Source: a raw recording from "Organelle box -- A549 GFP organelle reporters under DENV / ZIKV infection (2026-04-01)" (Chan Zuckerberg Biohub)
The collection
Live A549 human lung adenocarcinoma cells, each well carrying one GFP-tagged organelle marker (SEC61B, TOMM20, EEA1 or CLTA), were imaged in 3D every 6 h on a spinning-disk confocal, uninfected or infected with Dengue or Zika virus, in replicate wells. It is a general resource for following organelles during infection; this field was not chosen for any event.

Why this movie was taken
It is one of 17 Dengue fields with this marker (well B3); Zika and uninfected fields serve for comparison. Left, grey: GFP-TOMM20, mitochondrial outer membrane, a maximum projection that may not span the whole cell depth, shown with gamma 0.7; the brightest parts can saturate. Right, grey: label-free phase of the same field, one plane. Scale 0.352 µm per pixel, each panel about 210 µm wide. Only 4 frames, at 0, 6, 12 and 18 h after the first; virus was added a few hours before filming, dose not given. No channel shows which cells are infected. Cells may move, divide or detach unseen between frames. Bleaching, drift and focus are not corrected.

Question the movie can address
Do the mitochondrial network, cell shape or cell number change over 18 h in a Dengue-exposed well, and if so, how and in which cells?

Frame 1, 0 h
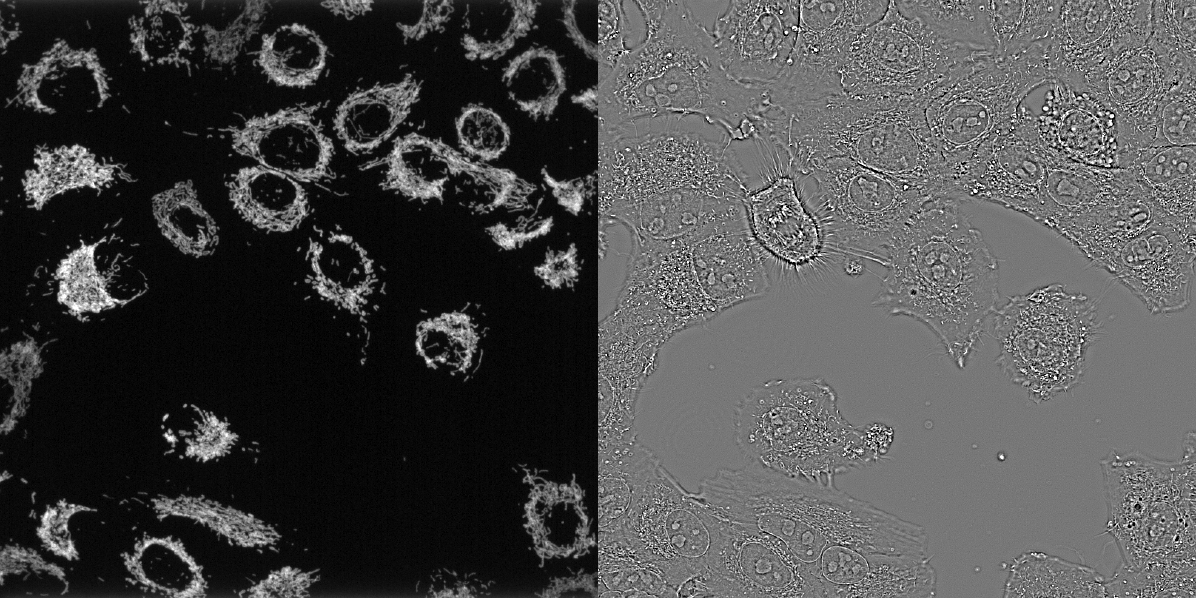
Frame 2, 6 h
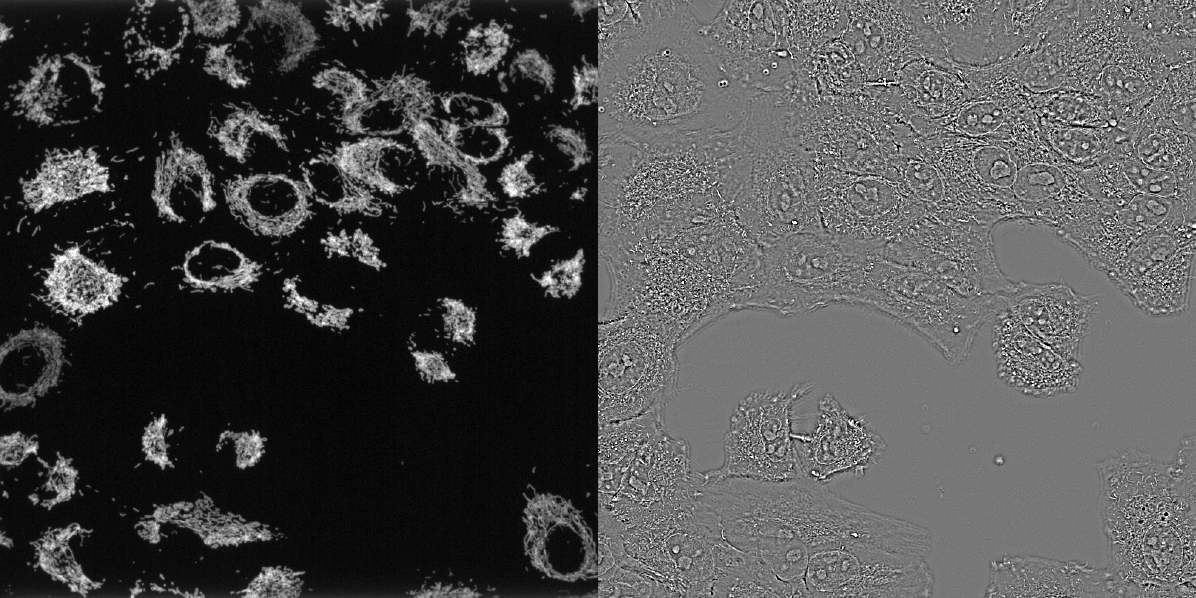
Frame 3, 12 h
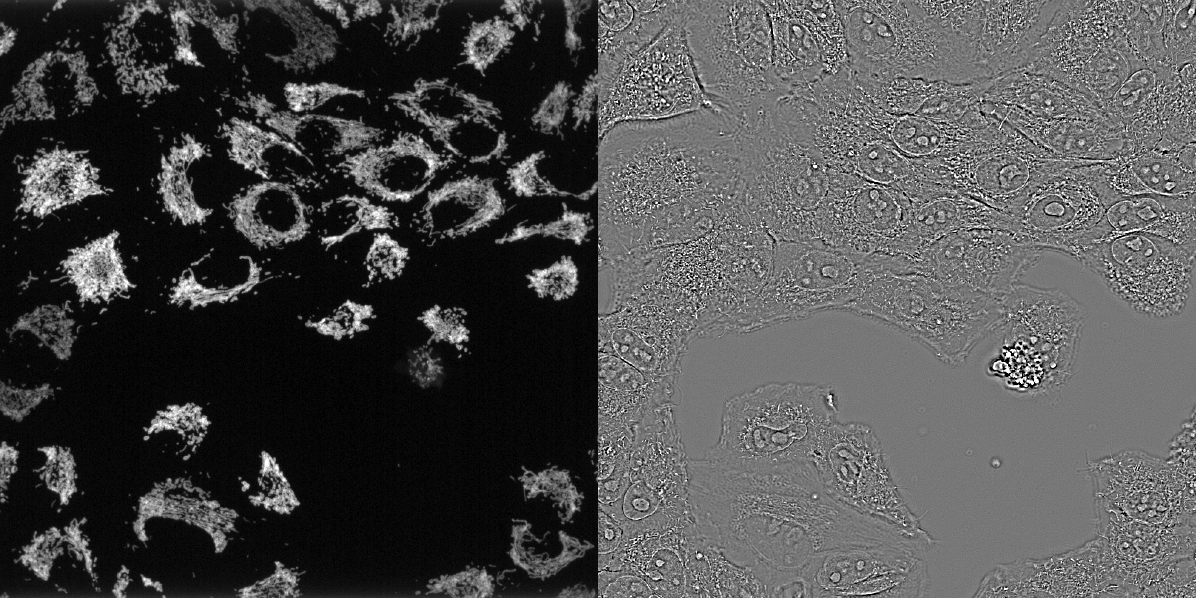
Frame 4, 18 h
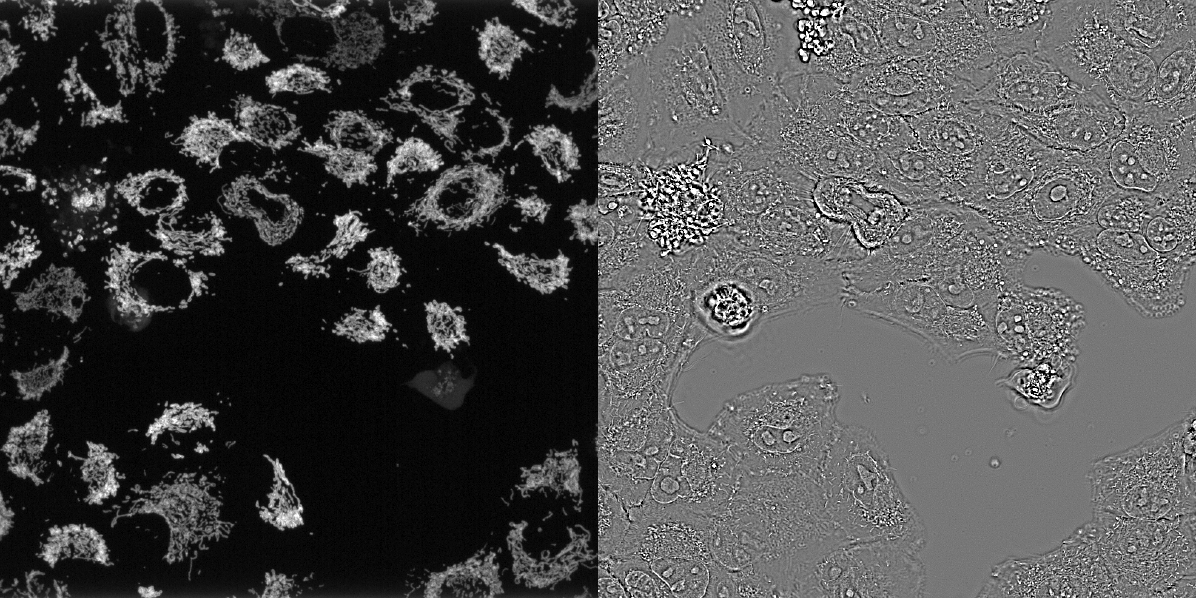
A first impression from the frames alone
Neighbouring cells with dense, bright mitochondria seem to stay undivided for 12 h, and dead bodies then lie at or near both positions. From 0 to 12 h both cells keep a crowded, bright TOMM20 mass while many neighbours divide. At 18 h one has broken into refractile blebs in place, and a rounded, hazy dead body lies near where the other stood. Death would then follow a pre-existing dense, non-dividing state instead of striking at random, and it would strike adjacent cells. Possible causes are a local infection focus, two related cells sharing a stressed state, G2 arrest, or death signals passed between neighbours. Identity is fairly secure for the large cell. It is weak for the second, because a living cell with a mitochondrial ring beside the body could be the survivor. The pair was picked after the outcome was known, and two cells are few.

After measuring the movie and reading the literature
Two mitochondria-rich neighbours, one surely dead by 18 h
Two neighbouring cells with the densest mitochondria in a Dengue-exposed field stayed undivided for 12 hours, and by 18 hours one was certainly and the other probably dead; but 8 of 8 comparably ranked bright cells in two other Dengue fields were followed by living-looking cells, and cells with ordinary or dim mitochondria died too, so dense mitochondria do not by themselves mark a cell for death.

Two neighbouring cells left of the gap carry the most crowded, brightest mitochondria nearby. This holds in the pixels: after undoing the display gamma, the lower cell ranks first in mean TOMM20 signal at 0, 6 and 12 h and the upper second or third, each with about two to three times the typical total. Neither has divided at any of these times.

By 18 h the upper cell is dead: refractile blebs fill its site and its mitochondria are fragments. The lower cell is less certain. A round corpse lies over the edge of a living ring-shaped cell whose nucleus is close to the lower cell's old position, which argues for survival. Its nucleolus and mitochondrial signal, however, match the neighbour on the right, displaced about 21 um. I put death of the lower cell at about 65%. The maximum projection superimposes corpse and living cell, so it cannot settle this.

Infection, cell-cycle state and signalling between cells cannot be tested: there is no marker for any of them. What can be tested is whether bright cells die, and that came out against the idea. The four brightest regions at 12 h in each of five other movies, chosen by number alone, were followed to 18 h: 20 of 20 positions hold intact mitochondria and no corpse, 8 of 8 in Dengue. Other deaths struck unlike cells. In the same field one daughter of a fresh division was dead by 12 h while its touching sister lived; in a second field of the well the dead cell had been 42nd of 43 in brightness. A giant binucleate cell there, with the largest signal in its field, survived undivided.

Some evidence goes the other way. By total rather than mean signal, a cell that died in the other Dengue well ranked 9th of 48, so two of four securely traced deaths, or three of five with the lower cell, were mitochondria-rich. Without the pair that prompted the claim it is one of three. Most bright survivors were compact cells that match the pair in rank but not in total. A modest effect of total content therefore stays open.

The record reports none of this and no paper was found. The nearest result opened, PMC5785974, shows that mitochondria-rich HeLa cells die more readily under TRAIL; PMC4696832 links Dengue, mitochondria and death in A549. What remains new is one certain and one probable death, too few for an association. Blinded tracking of all fields at 10-15 min with an end-point infection stain would decide.

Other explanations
These are not all mutually exclusive with the best explanation.
1. High total mitochondrial content modestly raises the chance of death (about 25%). FOR: U, probably L, and DENV2_2 are high in integrated signal; published for TRAIL in HeLa. AGAINST: daughter and dim-cell deaths; survival of the DENV1_3 giant. Not testable with 4-5 deaths.
2. L survived as ring cell S and the body is another cell lying on it (about 35%). FOR: nuclear position and left-sided mitochondria. AGAINST: nucleolar pattern and signal match K.
3. Local infection focus or death signals between neighbours: cannot tell. AGAINST as a rule: the touching sister of the corpse near (430,370) survived 12-18 h. FOR: U and the round body are close together.
4. U and L are sisters with a shared fate: cannot tell; already separate at 0 h.
5. G2 arrest or polyploidy: cannot tell. FOR: 2-3x signal and large nuclei; no DNA channel.
6. Imaging artefact. Saturation and focus in this movie cannot produce U's corpse, and GFP registration shifts are 5 px or less. Maximum projection, however, does affect the L case: it lays the corpse's haze and S's mitochondria on one plane, so the body's own GFP cannot be separated, and a projection that misses depth can change apparent density and content, as in rounded cells.

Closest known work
Nearest: PMC5785974 (opened, passages read). HeLa cells with more mitochondria (integrated MitoTracker Green signal in the first image, then tracked) are more prone to die under TRAIL; death was not coupled to division, and most sister cells shared fate. Same: mitochondrial amount measured before death in single cells. Differs: TRAIL rather than Dengue, many cells with a classifier. What is left as new here: only one certain and one probable death after a dense state in a Dengue-exposed A549 well, which establishes no association.
PMC4696832 (opened, passages read): Dengue in A549 impairs mitochondrial fusion by cleaving mitofusins and promotes cell death; no forecast of single-cell death from prior density in the passages read.
PMC9640912 (opened, search words death/A549/apopto gave no match): live single-cell ER imaging during Dengue infection.
PMC6299096 (abstract only): sister fates alike under cisplatin, not from proximity.
PMC12322191 (abstract only): C. elegans; mitochondrial density correlates with time to die in one cell, with low density proposed to matter.

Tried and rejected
A local-variance detector for corpses was useless: it flagged most of the monolayer. A saturated-phase detector found visible corpses (main: 1 at 12 h, 4 at 18 h) and none in uninfected2_2, but flagged vacuole-filled attached cells in uninfected2_6 and missed round bodies in ZIKV1_8 at 18 h; its counts are not death rates and do not establish that control wells lack death. A blebbed-looking cell is also present at 0 h in uninfected2_2. Frame 2 of that movie is dim and defocused. Phase registration failed. The bodies at (216,24) in the main movie and near the top edge of DENV1_3 at 18 h could not be traced back, nor were the ZIKV round bodies, so the traced deaths are a partial sample. In the brightest-cell test two pairs of regions (ZIKV #2/#3, uninfected2_2 #1/#2) are adjacent or parts of overlapping masses, and identity from 12 to 18 h was judged by position, not tracked. Two Dengue and two Zika movies on the list were not opened.

